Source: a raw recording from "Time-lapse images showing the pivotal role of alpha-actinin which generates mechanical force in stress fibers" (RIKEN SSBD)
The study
The authors use mouse C2C12 myoblasts expressing either an shRNA against all four isoforms of the actin crosslinker alpha-actinin (a knockdown, not a knockout) or a non-targeting control shRNA. The dataset holds confocal time-lapse of stress fibers, FRAP of GFP-actin, and 4-hour phase-contrast migration movies on glass or soft 2.3 kPa polyacrylamide gel.

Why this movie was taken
It is one of several recordings of the non-targeting control on glass, collected for comparison with knockdown cells and with the gel. Live cells were seeded sparsely on fibronectin-coated glass and grown overnight. Grey is phase contrast (Nikon BioStation IM, 37 C, 5% CO2); there is no fluorescence, so no protein is marked. Single panel, 25 frames, 10 min apart, 0 to 240 min; 0.441 µm per pixel, field 353 x 265 µm. No stimulus or drug is recorded. Seven focal planes 2 µm apart were taken; one, the sharpest overall, is shown throughout. Contrast is fixed, so bright halos can clip, and drift and background are uncorrected. Any whole-field brightness change is probably instrumental, and stationary blurred rings or shading are probably out-of-focus material or optics (both inferred). The recording was not chosen for what it shows and may be uneventful.

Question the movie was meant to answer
How, if at all, do single control cells on glass move and change shape over 4 hours?

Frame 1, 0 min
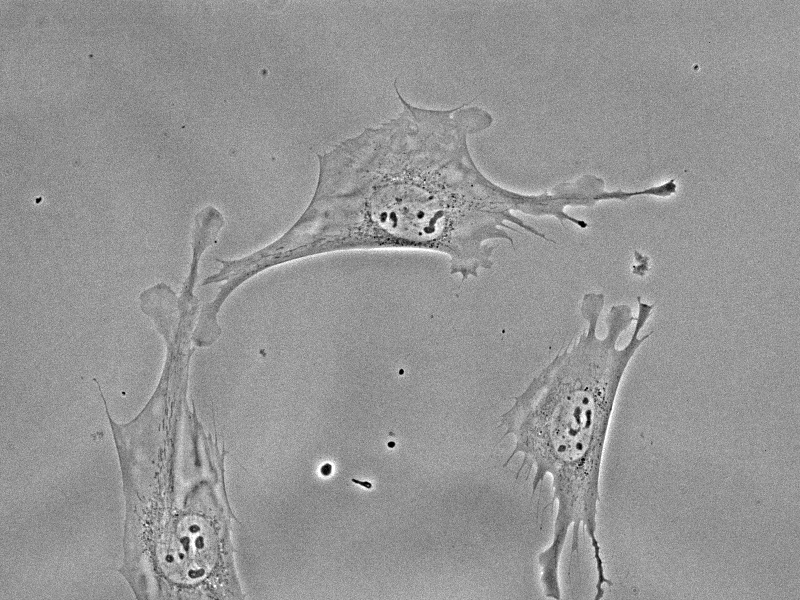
Three C2C12 myoblasts, mouse muscle precursors still mononucleate, are spread and well anchored on fibronectin. In cells like these, integrin adhesions grip the matrix, Arp2/3-driven actin assembly pushes out thin lamellipodia, and myosin II pulls on stress fibers that alpha-actinin crosslinks and ties to the adhesions. Migration requires these to be out of balance, with protrusion winning at one end while adhesions release at the other. These control cells should retain their alpha-actinin, so the movie asks how that machinery behaves on rigid glass, which in many adherent cells favours strong adhesion and high tension.

At the start the cells look tense and weakly or multiply polarized. Their smooth, inward-curving edges span pointed corners, as expected when contractile cortex pulls between fixed adhesions. Rows of short dark rods along the lower-left cell's process are more likely organelles such as mitochondria, lined up along its microtubules, than stress fibers. Thin, fan-shaped lobes at several process tips suggest competing protrusions, while the upper cell's narrow, dark-tipped process and the lower-right cell's spiky side and thin tails may be retracting; one frame cannot show direction. The upper and lower-left cells' processes lie close enough to touch. Flat interphase nuclei with prominent nucleoli, ringed by granular organelles, indicate healthy cells that are not dividing.

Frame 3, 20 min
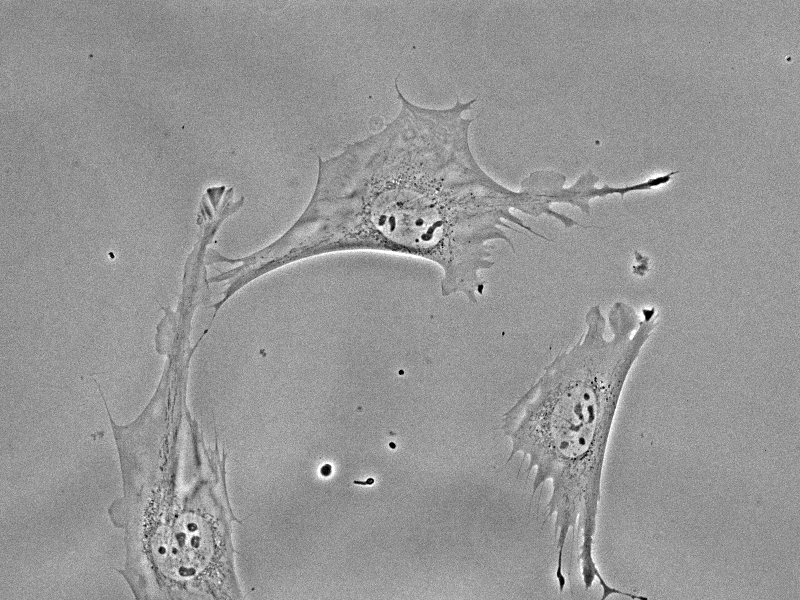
The cells are testing their surroundings without travelling: thin protrusions form and collapse within about 10 minutes while nuclei and main edges stay nearly fixed. The upper cell's lower lobe spreads into a broad sheet by 10 min, then shrinks back to spikes with a small dark clump. The lower-right cell remodels three front lobes into one slender and one broad lobe, then shortens both and gathers a thick, dark tip. Probably, bursts of branched actin assembly push out lamellipodia that fail to build lasting adhesions, so retrograde flow and myosin pull them back.

The upper cell's long process flattens at its tip, then thickens again at about the same reach, so its dark tip reflects cycling rather than the steady retraction I suggested earlier. Its lobe beside the lower-left cell does withdraw, leaving a thin strand, possibly a retraction fiber held by residual adhesion; contact-triggered withdrawal is possible but unproven. Persistent corners and concave edges suggest that anchorage and tension remain balanced.

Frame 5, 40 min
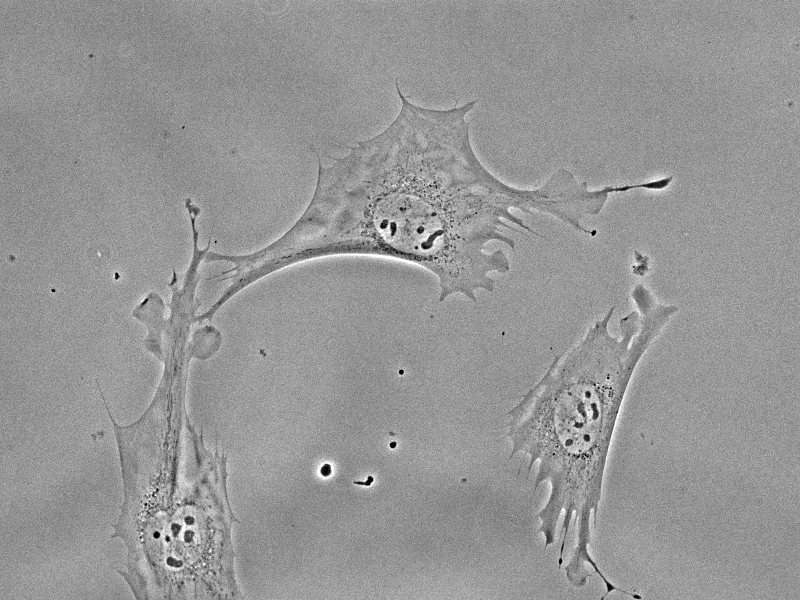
The cells are still relocating protrusion rather than migrating. The lower-left cell changes most: the fan at its process tip collapses to a thin strand with a small dark knob, while lamellipodia spread from both sides of the shaft tens of micrometres behind it. Actin assembly has probably shifted to the flanks as the tip lost adhesion and was pulled thin. The lobe on one side spreads by 30 min and is a narrow-necked paddle by 40; the one on the other side arises beside the upper cell's foot, so any contact there is not simply suppressing protrusion.

The upper cell's lower sheet again spreads at 30 min and shrinks back to spikes. Its long process first narrows and sends out a side branch, then a thin sheet fills the gap between them, as expected if the branch's adhesions supported spreading.

The lower-right cell replaces one front lobe with another, yet small lobes also form among its tails, so it has no committed rear. Nuclei shift by at most a few micrometres.

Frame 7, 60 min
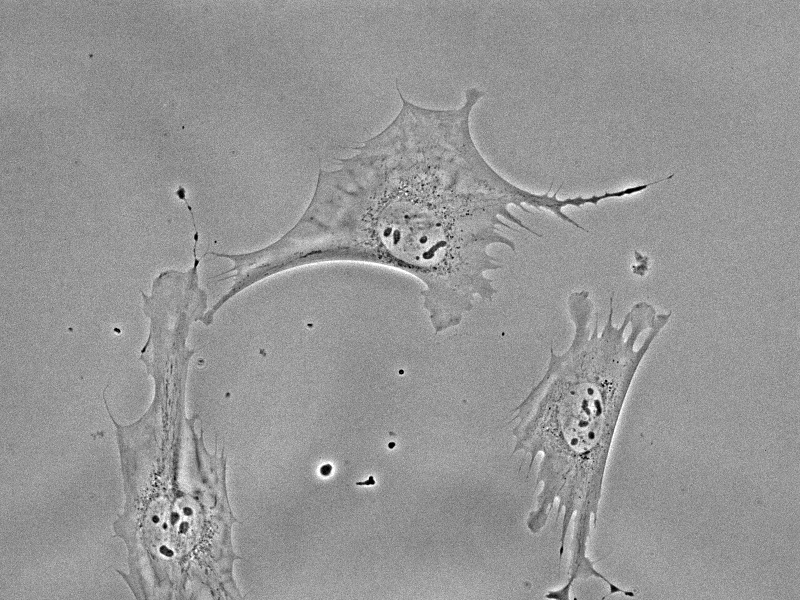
The lower-left cell reverses the tip loss seen by 40 min. The lobe on its outer flank first extends toward the tip, then a thin sheet fills the gap to the shaft, giving the process a broad, blunt front by 60 min. Its other lobe, beside the upper cell's foot, withdraws. The old tip persists as a beaded thread ending in a knob, probably a retraction fiber still held by residual adhesion. This cell's nucleus shifts or deforms by a few micrometres toward the front, too little to call migration. Its two-lobed outline could be two overlapping nuclei, so my "mononucleate" is uncertain for this cell.

The upper cell's lower sheet spreads a third time and, though narrower by 60 min, keeps its reach; the nucleus moves about 4–5 µm toward it, possibly as traction builds there. The sheet between its long process and side branch is lost, leaving spikes, yet both tips barely move, suggesting their adhesions outlast the lamellipodium.

The lower-right cell swaps front lobes again, its nucleus almost fixed.

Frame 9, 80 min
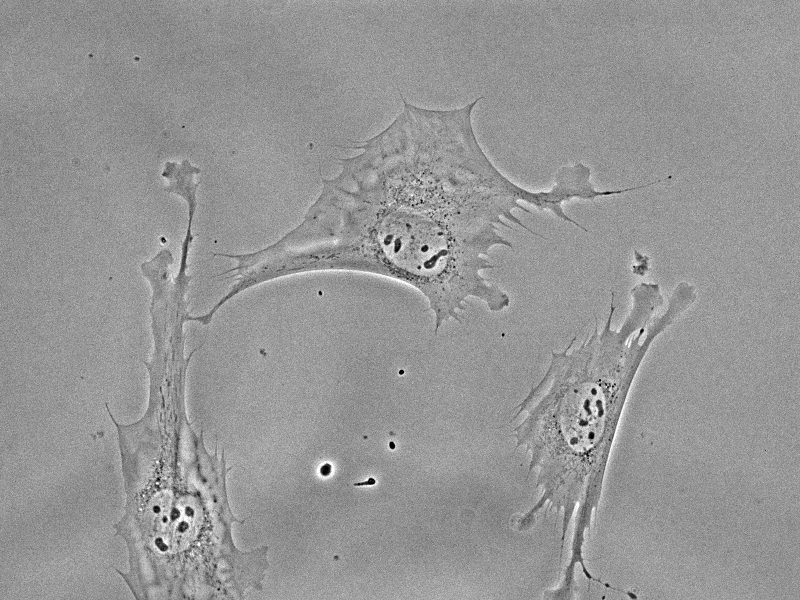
The lower-left cell reclaims ground it had lost: by 70 min its process pushes a broad lobe about 35 µm along the beaded thread, nearly to the knob. By 80 min the shaft has thinned behind a fan that reaches slightly farther. The old retraction fiber probably guided this regrowth, its residual adhesions giving new actin protrusion a foothold. The blunt flank front beside it narrows, and a new side lobe near the cell body persists.

The upper cell's lower sheet rounds out, then collapses to spikes as a club-shaped lobe forms beside it. Even so, the nucleus and concave edge shift another 3–4 µm that way, hinting at slow body displacement. Its long process grows a side sheet while the tip thins in place. Its foot is drawn into a narrow bridge to the neighbour's shaft; contact looks likely, but phase contrast cannot show a junction.

The lower-right cell advances two front lobes, and one tail branch thins to a beaded thread, suggesting a weakening rear, though its nucleus hardly moves.

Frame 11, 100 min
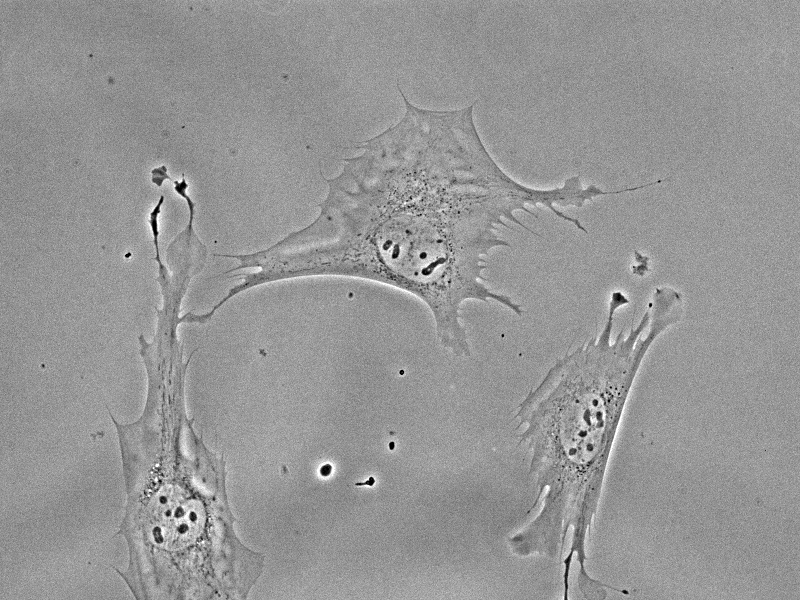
The lower-right cell now looks less like one with a failing rear. Its front lobes collapse to spikes by 90 min; a new stalked lobe appears, then shrinks to a dark knob as the outer process spreads again. At the tail end, a knobbed protrusion is replaced by a sheet that broadens through 100 min, though one tail thins to a thread. The nucleus shifts about 5 µm toward the tails, so my suggestion of a weakening rear was premature: traction probably competes between both ends.

The lower-left cell loses the tip fan by 90 min, leaving dark clumps, one now seemingly detached. The flank lobe grows about 20 µm, then collapses to a thread while a lobe spreads along the neighbouring shaft. Regrowth along the old fiber therefore did not produce durable anchorage.

The upper cell puts out two lower lobes by 90 min; one lengthens and the other shrinks to a spike. Its nucleus and concave edge creep only 2–3 µm that way, and the bridge to its neighbour holds.

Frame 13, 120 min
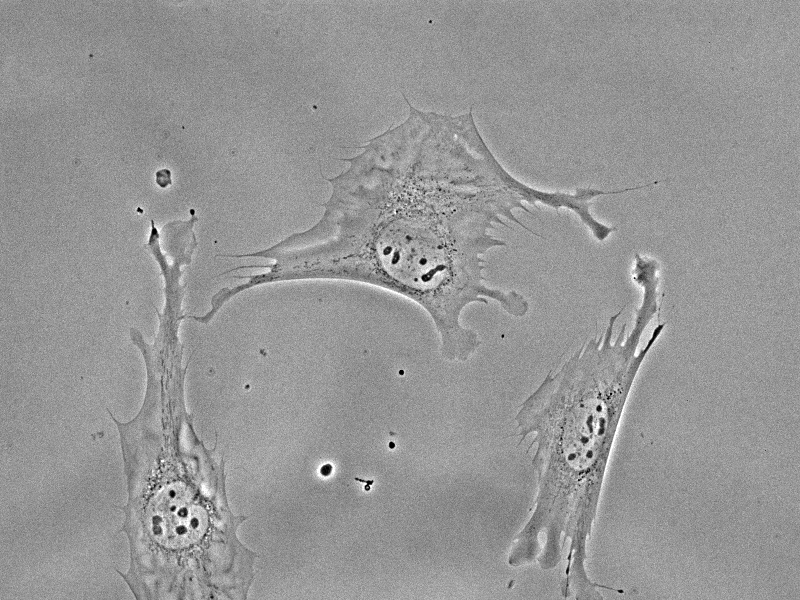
The lower-right cell switches its leading protrusion. By 110 min a new lobe fills the space beside the outer process. By 120 min it has lengthened about 15 µm and reached a fragment lying on the glass, whose near side is pulled 4–5 µm toward the cell, a sign that the lobe already grips and exerts traction. Meanwhile the outer process, thick and knobbed, shortens by a similar distance into a dark strand. Probably actin assembly and adhesion build up in one lobe as myosin pulls in the other. Its tail sheet collapses to prongs, then respreads as rounded lobes; the nucleus hardly moves, so both ends still compete.

The lower-left cell alternates between its two tips: one fans out by 110 min, the other by 120, with little nuclear shift. The clump ahead is now isolated and rounded, supporting detachment. Its nucleus turns by roughly 20° and its deep cleft turns with the nucleoli, so one lobed nucleus or two pressed together both remain possible.

The upper cell's gap sheet comes and goes, but the side branch gains roughly 10 µm and both lower lobes spread. Its bridge to the neighbour thins to a fine strand as the foot pulls back, so that contact, if adhesive, is weakening.

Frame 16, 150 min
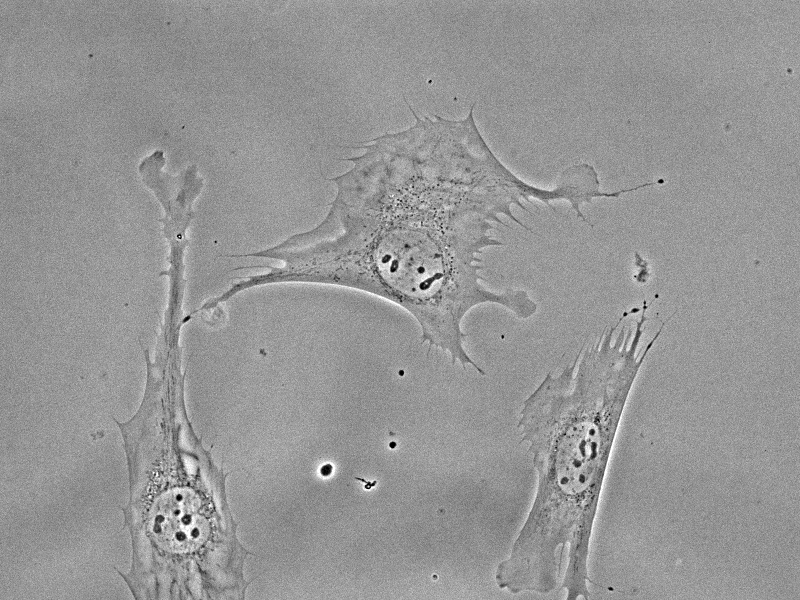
The lower-right cell is shifting its polarity toward what I called its tails. Its front loses hold: the lobe that reached the fragment roughens by 130 min, then contracts into a dark strand by 140, leaving the fragment behind and only spikes and beaded threads by 150. At the opposite end, prongs respread into a broad sheet. The nucleus moves about 11 µm that way, mostly after 130 min, the largest step so far. Probably, adhesion failure at the old front let myosin-driven tension pull the cell toward its better-anchored end, so "front" and "tail" no longer fit.

The lower-left cell's process gains about 25–30 µm, fanning out by 140 min and forking by 150, while its shaft lobes disappear. The clump it shed earlier is no longer separate once the fork reaches that place, so the process has probably covered it or taken it back. Its nucleus does not follow, so this is elongation rather than migration.

The upper cell's lower sheet collapses, respreads broadly, then tapers to spikes; its nucleus creeps another 4 µm that way. The side branch shrinks to a spike. The bridge still reaches its neighbour, now knobbed, so that contact persists.

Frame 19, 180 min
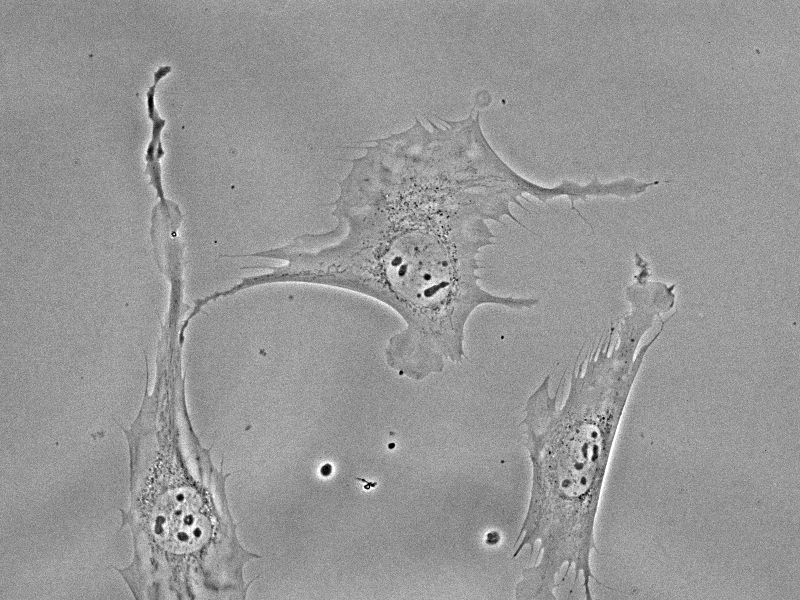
The lower-left cell keeps lengthening without migrating: its process gains nearly 40 µm, about half of that by 160 min and little after 170, while its nucleus shifts only about 2 µm. The forked fan becomes a club on a narrow neck, then a thick, dark, beaded strand; thin sheets spread behind it on the shaft. Probably the tip has lost most of its flat adhesive contact, so the new length is precarious.

The lower-right cell does not follow through on its turn toward the tails. Its broad tail sheet collapses by 160 min to a dark-knobbed strand and a flank lobe comes and goes, while the old front regrows, contracts and respreads to the fragment. Its nucleus barely moves, so I read too much into the 150 min step: adhesion at either end is short-lived.

The upper cell's nucleus shifts another 5 µm as its lower lobes recycle. Its foot spreads against the neighbour's shaft, then thins to a strand; contact persists, so the creep has not broken it.

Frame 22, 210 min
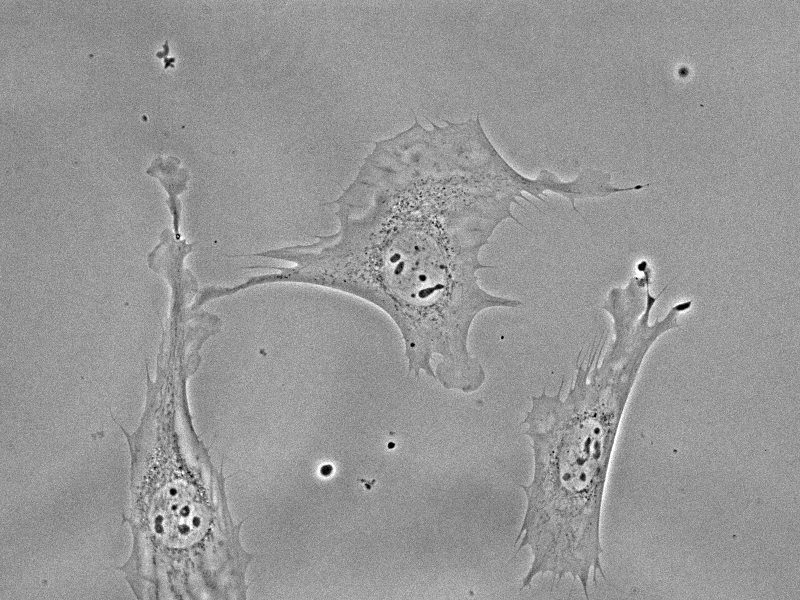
The lower-left cell loses the length it had gained, as its beaded tip suggested it might. The dark strand breaks into clumps joined by fine thread at 190–200 min; by 210 min no link is visible, and the process ends in a small new fan about 40 µm short of its 180 min tip. Myosin tension and membrane thinning probably sever the strand. The outermost clump does not simply stay pinned to the fibronectin: it changes shape and lies about 6 µm farther out by 210 min. The nucleus moves only about 3 µm, so the cell pays for this in lost material without travelling.

The lower-right cell withdraws its tail sheet to short spikes by 200 min. At the front, one outer lobe contracts to a strand still reaching the fragment, a second fans out then thickens, and a third spreads. Its nucleus moves only about 2 µm, so rear release has not yet become migration.

The upper cell switches between its two lower lobes in successive frames, suggesting competition for actin assembly. A small particle on the glass, met by a lobe's edge at 180 min, is probably the one lying about 9 µm inward at 190 and 13 µm inward at 200, where it stops. Such transport fits rearward actin flow, which carries lamellipodium-bound beads toward the nucleus in 3T3 fibroblasts [PMC5299216]. The cell's nuclear creep pauses, and its foot, spreading again, still meets the neighbour.

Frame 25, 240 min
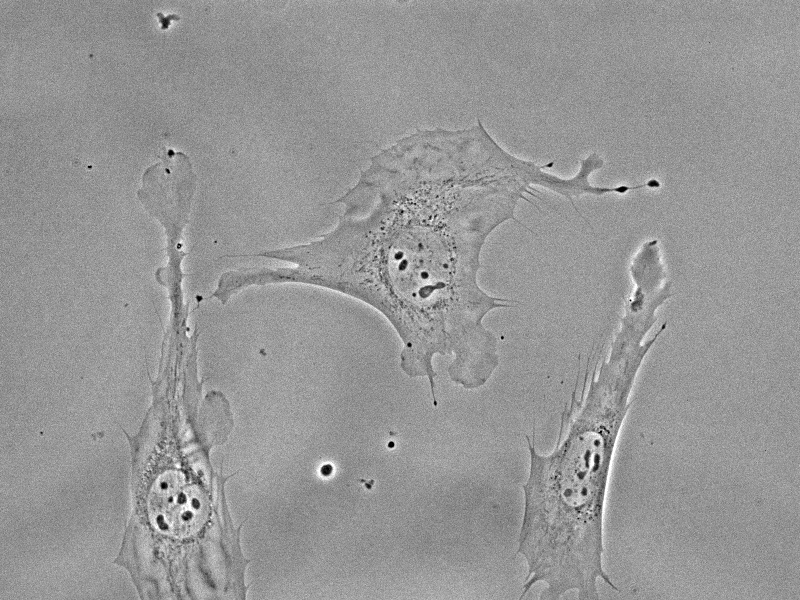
The cells end the recording still remodelling their edges more than they travel. The lower-right cell merges its front lobes into one sheet by 230 min, which narrows and extends about 16 µm by 240. The fragment it covers moves 7–8 µm toward the cell body in that last step. Rearward actin flow may carry it, but so may pulling by the body, because the nucleus moves about 6 µm in the same direction, toward the tails, over these 30 min as the flank lobe collapses and the cell becomes spindle-shaped. The front thus extends one way while the body goes the other: protrusion and body movement remain uncoupled.

The lower-left cell's fan collapses, regrows and becomes a broad paddle; its nucleus shifts about 5 µm toward it. The severed remnant ahead changes shape and moves about 16 µm away, nearly all of it after 220 min and along the line of the old process; it may be a motile fragment or loosely tethered material.

The upper cell's nucleus barely moves while its lower lobes recycle and its long process beads. Its foot pulls back, leaving at most a knobbed thread to the neighbour.

Over four hours, these control cells combined rapid, reversible protrusion with slow body creep.

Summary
On fibronectin-coated glass, these C2C12 myoblasts couple fast, short-lived protrusion to slow body movement. Lamellipodia form and collapse within 10–20 minutes, probably as actin assembly outpaces and then loses to retrograde flow and myosin tension. Concave edges pinned at corners indicate sustained anchorage.

The lower-left cell elongates most (130–180 min), then its thin tip breaks (190–210 min) and it regrows a paddle by 240 min. The lower-right cell alternates between opposite ends. Its nucleus first creeps about 6 µm toward the front, then from 90 min moves toward the former tails, mainly after 130 min, while its old front extends the other way, leaving a spindle by 240 min. The upper cell is the most consistent: its lower lobes advance, and its opposite edge loses a pinned corner between 100 and 180 min and draws inward.

My interval notes underplayed the cumulative movement. From 0 to 240 min the nuclei are displaced about 25 µm (upper), 18 µm (lower-left) and 20 µm (lower-right), while debris on bare glass stays put. The pace is uneven: the upper nucleus creeps steadily, about 9 µm/h, until 170–180 min and then stops, and the lower-left nucleus moves mainly before 70 min and after 180.

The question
The movie answers the question partly. It clearly shows how these three cells change shape: they constantly recycle lobes, extend and break long processes, and become narrower (lower-right) or gain a rounded rear (upper). Comparing 0, 100, 180 and 240 min shows this best. They also move, each nucleus by 18–25 µm net, but only the upper cell pairs forward lobes with rear withdrawal, as expected for directional migration. The lower-left cell mostly remodels its process, its nucleus following in two bouts, and the lower-right stretches both ways. In two other control fields on glass, one tracked cell each moved its nucleus about 30 µm in the same time, so this slow pace is not peculiar to this field. Three cells, one of them cut by the field edge and two possibly touching, still cannot define typical control behaviour. Nor can this movie alone show what alpha-actinin or substrate stiffness contributes.

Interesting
1. Nuclei rotate. The lower-left nucleus turns about 90° by 130–140 min, then back about 35° from 180 to 240; the upper nucleus turns about 30° in the same sense, while the lower-right stays within about 10°. The whole nucleolar pattern, and the lower-left nucleus's cleft, turn together, so I am fairly confident this is rotation rather than rearranging nucleoli. The cause is not visible. Actomyosin turns nuclei of isolated Caco-2 cells at about 50° per hour [PMC12387757]; dynein acting through nuclear-envelope linkers is an alternative. Faster imaging of labelled chromatin, with myosin, dynein or linker disruption, would separate them.

2. The lower-left cell sheds process material, and one remnant later moves about 16 µm, nearly all of it after 220 min and along the line of the old process. It could be a motile cytoplasmic fragment or loose, drifting debris. I am confident of the breakage and unsure of the motility. Membrane and actin labels would show whether it is sealed and has its own lamellipodium.

3. Cells drag objects on the glass toward themselves once a lobe covers them. The lower-right cell's fragment stays put until 110 min, its near side is pulled 4–5 µm when a lobe first reaches it at 120 min, and it moves another 10–13 µm between 180 and 240 min. A small particle under the upper cell's lobe probably moves about 13 µm inward between 180 and 200 min. Rearward actin flow or process contraction could pull them; beads on 3T3 lamellipodia ride that flow at about 3 µm/min [PMC5299216], fast enough. I am confident of the fragment's movement but not the cause. Fibronectin beads with labelled actin and myosin inhibition would separate these.

